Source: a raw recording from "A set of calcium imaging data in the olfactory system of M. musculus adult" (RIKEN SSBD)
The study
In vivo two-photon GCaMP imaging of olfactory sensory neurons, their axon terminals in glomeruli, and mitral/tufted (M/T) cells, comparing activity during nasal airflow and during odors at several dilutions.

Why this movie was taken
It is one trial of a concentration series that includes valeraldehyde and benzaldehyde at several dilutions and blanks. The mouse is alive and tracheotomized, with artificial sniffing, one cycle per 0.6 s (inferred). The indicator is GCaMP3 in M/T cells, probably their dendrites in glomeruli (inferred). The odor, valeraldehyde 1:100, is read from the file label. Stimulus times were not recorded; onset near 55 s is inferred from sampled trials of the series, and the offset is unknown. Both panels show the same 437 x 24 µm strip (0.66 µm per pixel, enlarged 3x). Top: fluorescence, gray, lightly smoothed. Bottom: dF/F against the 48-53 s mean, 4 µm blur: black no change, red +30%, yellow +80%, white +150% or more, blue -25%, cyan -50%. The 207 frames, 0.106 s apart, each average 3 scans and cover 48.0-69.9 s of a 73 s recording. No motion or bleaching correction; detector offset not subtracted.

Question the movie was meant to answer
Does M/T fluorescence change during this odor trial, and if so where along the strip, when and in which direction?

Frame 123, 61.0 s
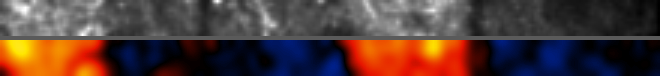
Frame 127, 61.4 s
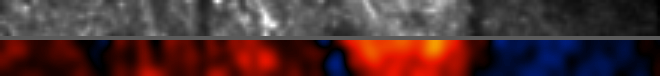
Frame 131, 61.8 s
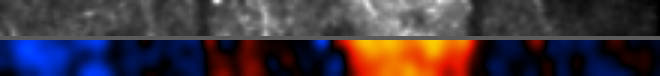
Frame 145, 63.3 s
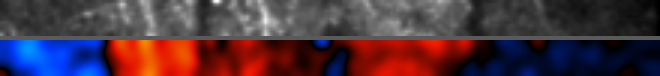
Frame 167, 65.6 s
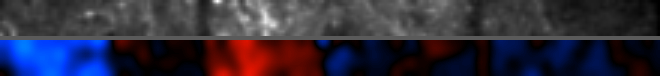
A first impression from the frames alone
The end glomerulus switches from excitation to lasting near-silence in one smooth fall. Seen: calcium falls from about +50% (61.0 s) to +6% (61.4 s) and -15 to -20% (61.8 s), then stays 20-25% low to the end, within the same inner edge and almost without sniff pulses. Known: an indicator decays only to its resting level unless ongoing activity is also lost. Inference: the notes' values roughly fit one relaxation toward the final floor (time constant near 0.3-0.4 s). If so, odor drive and tonic/airflow activity stopped together, rather than inhibition arriving as a second, later step. The floor may be close to this tuft population's silent level. An off-switch lasting over 8 s in one glomerulus while neighbours keep pulsing is not explained by sniff-by-sniff drive. Candidates are lasting presynaptic inhibition of the axons, afterhyperpolarization of the sensory neurons, or intraglomerular inhibition.

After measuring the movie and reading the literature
Odor-excited glomeruli dip below rest afterwards
In one mouse, two patches of smell-centre output branches dropped below their resting brightness after every odor trial that had strongly excited them (7 of 7), and in 3 of those 7 they almost stopped following the sniff rhythm, but the cause was not tested.

First, what could not be tested: the cause. Sensory axons, glutamate, inhibition blockers, valve times, breathing and same-dose repeats are all missing. These are single trials in one mouse, and two glomeruli carry the result.

The observation holds. In valeraldehyde 1:100 the end glomerulus is strongly excited, crosses its resting level at about 61.5 s and stays below it to the end of the clip (-36% on the linearised gray panel, -23% on the colour scale). Its sniff pulses shrink about sevenfold, from 3.6% to 0.5% of baseline brightness, then begin to return. Injected normal pulses would have been detected. The dip has a sharp inner edge, is deepest where excitation was strongest even after removing brightness, and comes without a matching image shift. Three-scan averaging weakens this rhythm by only 5% and cannot produce the change; the excerpt does cut off the recovery.

The dip follows excitation. Across the four odor movies, the two excited glomeruli dipped to between -11 and -36% in 7 of 7 cases, below -15% in 5. None of 17 non-excited region-trials and none of 6 blank regions went below -15%. Within the end group it repeats with benzaldehyde 1:8100 and, recovering, with valeraldehyde 1:300.

The loss of sniff pulses is less tidy. It is near complete in 3 of 7 excited cases, but also in 4 of 17 non-excited ones (the dim and far ends at 1:100 and 1:300). End-group pulses are small to begin with and weaken to 41% even in the blank. Neither depth nor pulse loss scales detectably with response size (n=7). "Neighbours keep pulsing" is true of g2 and g3 only.

The reader's kinetic inference is not established. No second step is visible, but a shouldered fall fits better than one exponential from the last pulse, and separate stopping times up to 0.9 s apart are not excluded by the later fall. Drive need not have stopped together, and the floor is not proven to be a silent level.

I favour reduced sensory input (55%) over direct inhibition or afterhyperpolarization of the output cells (35%). Suppressed M/T calcium usually accompanies reduced glutamate (PMC8059884), but here that is only inference.

The source paper was not found; the file name suggests that it plots these trials. The nearest opened paper, PMC13066794, already describes persistent inverted states after odor in mouse M/T glomeruli. What is left as new is sniff-resolved near-loss of pulses in 3 of 7 excited cases, an incremental point.

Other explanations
1) Direct intraglomerular inhibition or M/T afterhyperpolarization, about 35%. For: follows excitation pixel by pixel (r=-0.80 and -0.83 in Val 1:100 and Bz 1:8100). Against: must last over 8 s and flatten sniff pulses; not decisive.
2) Indicator decay to rest: rejected, since F goes below the pre-odor mean and pulses shrink.
3) Motion, focus, bleaching, saturation: about 2%.
4) Projection, averaging or excerpting: each frame averages 3 scans, which attenuates 1.67 Hz by only 5% and equally before and after. The gray mean over the strip and the colour map agree in sign and timing. The excerpt ends at 69.9 s, so recovery time is cut off; the 48-53 s reference could be raised by earlier trials, but the pulse loss does not depend on it.
5) Global stop of airflow: rejected, g2 and g3 pulses continue in all movies. A local airflow change is possible for the dim and far ends.
6) Lateral inhibition from g4: unlikely, since in Bz 1:8100 the end group is silent with g4 near baseline.
7) Reader's claim that odor and resting drive stopped together: not shown, because delays of 0-0.9 s are not separated and the resting drive is sampled once per 0.6 s sniff.

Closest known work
Nearest: PMC13066794 (opened, passages): mouse M/T glomerular dendrites, two-photon GCaMP6f, 5 s odors; OFF responses are inverted relative to ON and persist after offset. Same: an inverted state lasting seconds after odor in M/T dendrites. Different: population vectors; the passages read do not describe sniff-pulse loss, and the authors list concentration and mechanism as untested. Left as new here: single-trial, sniff-resolved near-loss of pulses in 3 of 7 excited cases.
PMC8059884 (opened, passages): M/T calcium suppression mostly matches reduced glutamate; measured from odor onset to 0.5 s after odor, not after strong excitation.
PMC7198493 (opened, passages): sensory neurons silenced by repeated odor or mechanical stimulation when OMP is missing; slices and mutants.
PMC4585128 (opened, no passage matched; abstract seen): habituation of the next odor response, attributed to reduced peripheral input.
PMC3610170 (opened, passages): apparent offset responses from sniff bursts in awake mice. PMC7335155 (opened, passages): mixture antagonism. PMC5517565 (opened, no match). The literature search was limited to ten queries.

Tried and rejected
Tests that came out against the reading:
- Dose or response-size scaling: excitation versus depth rho -0.21 (p=0.64), versus pulse ratio rho -0.29 (p=0.53), n=7. Not supported; my earlier 'dose-related' wording is dropped.
- Pulse loss specific to excited glomeruli: fails, 3 of 7 against 4 of 17.
- End-group pulses as a stable reference: ratio 0.41 in the blank and 0.33 in Val 1:2700 without a dip; baseline pulses not significant in Val 1:300 (p=0.08).
- Full silence: residual modulation is present and growing.
- One- versus two-process kinetics: not discriminating.
- Common floor as the silent level: 0.170 and 0.166 in two trials, but strip brightness also differs.
- Clean blank: no, the end group rises about 20% from 55 s.
Tests needed but not possible here: sensory-axon or glutamate imaging, GABA block, recorded valve and breathing times, repeats of the same dose, more mice, a longer recording.

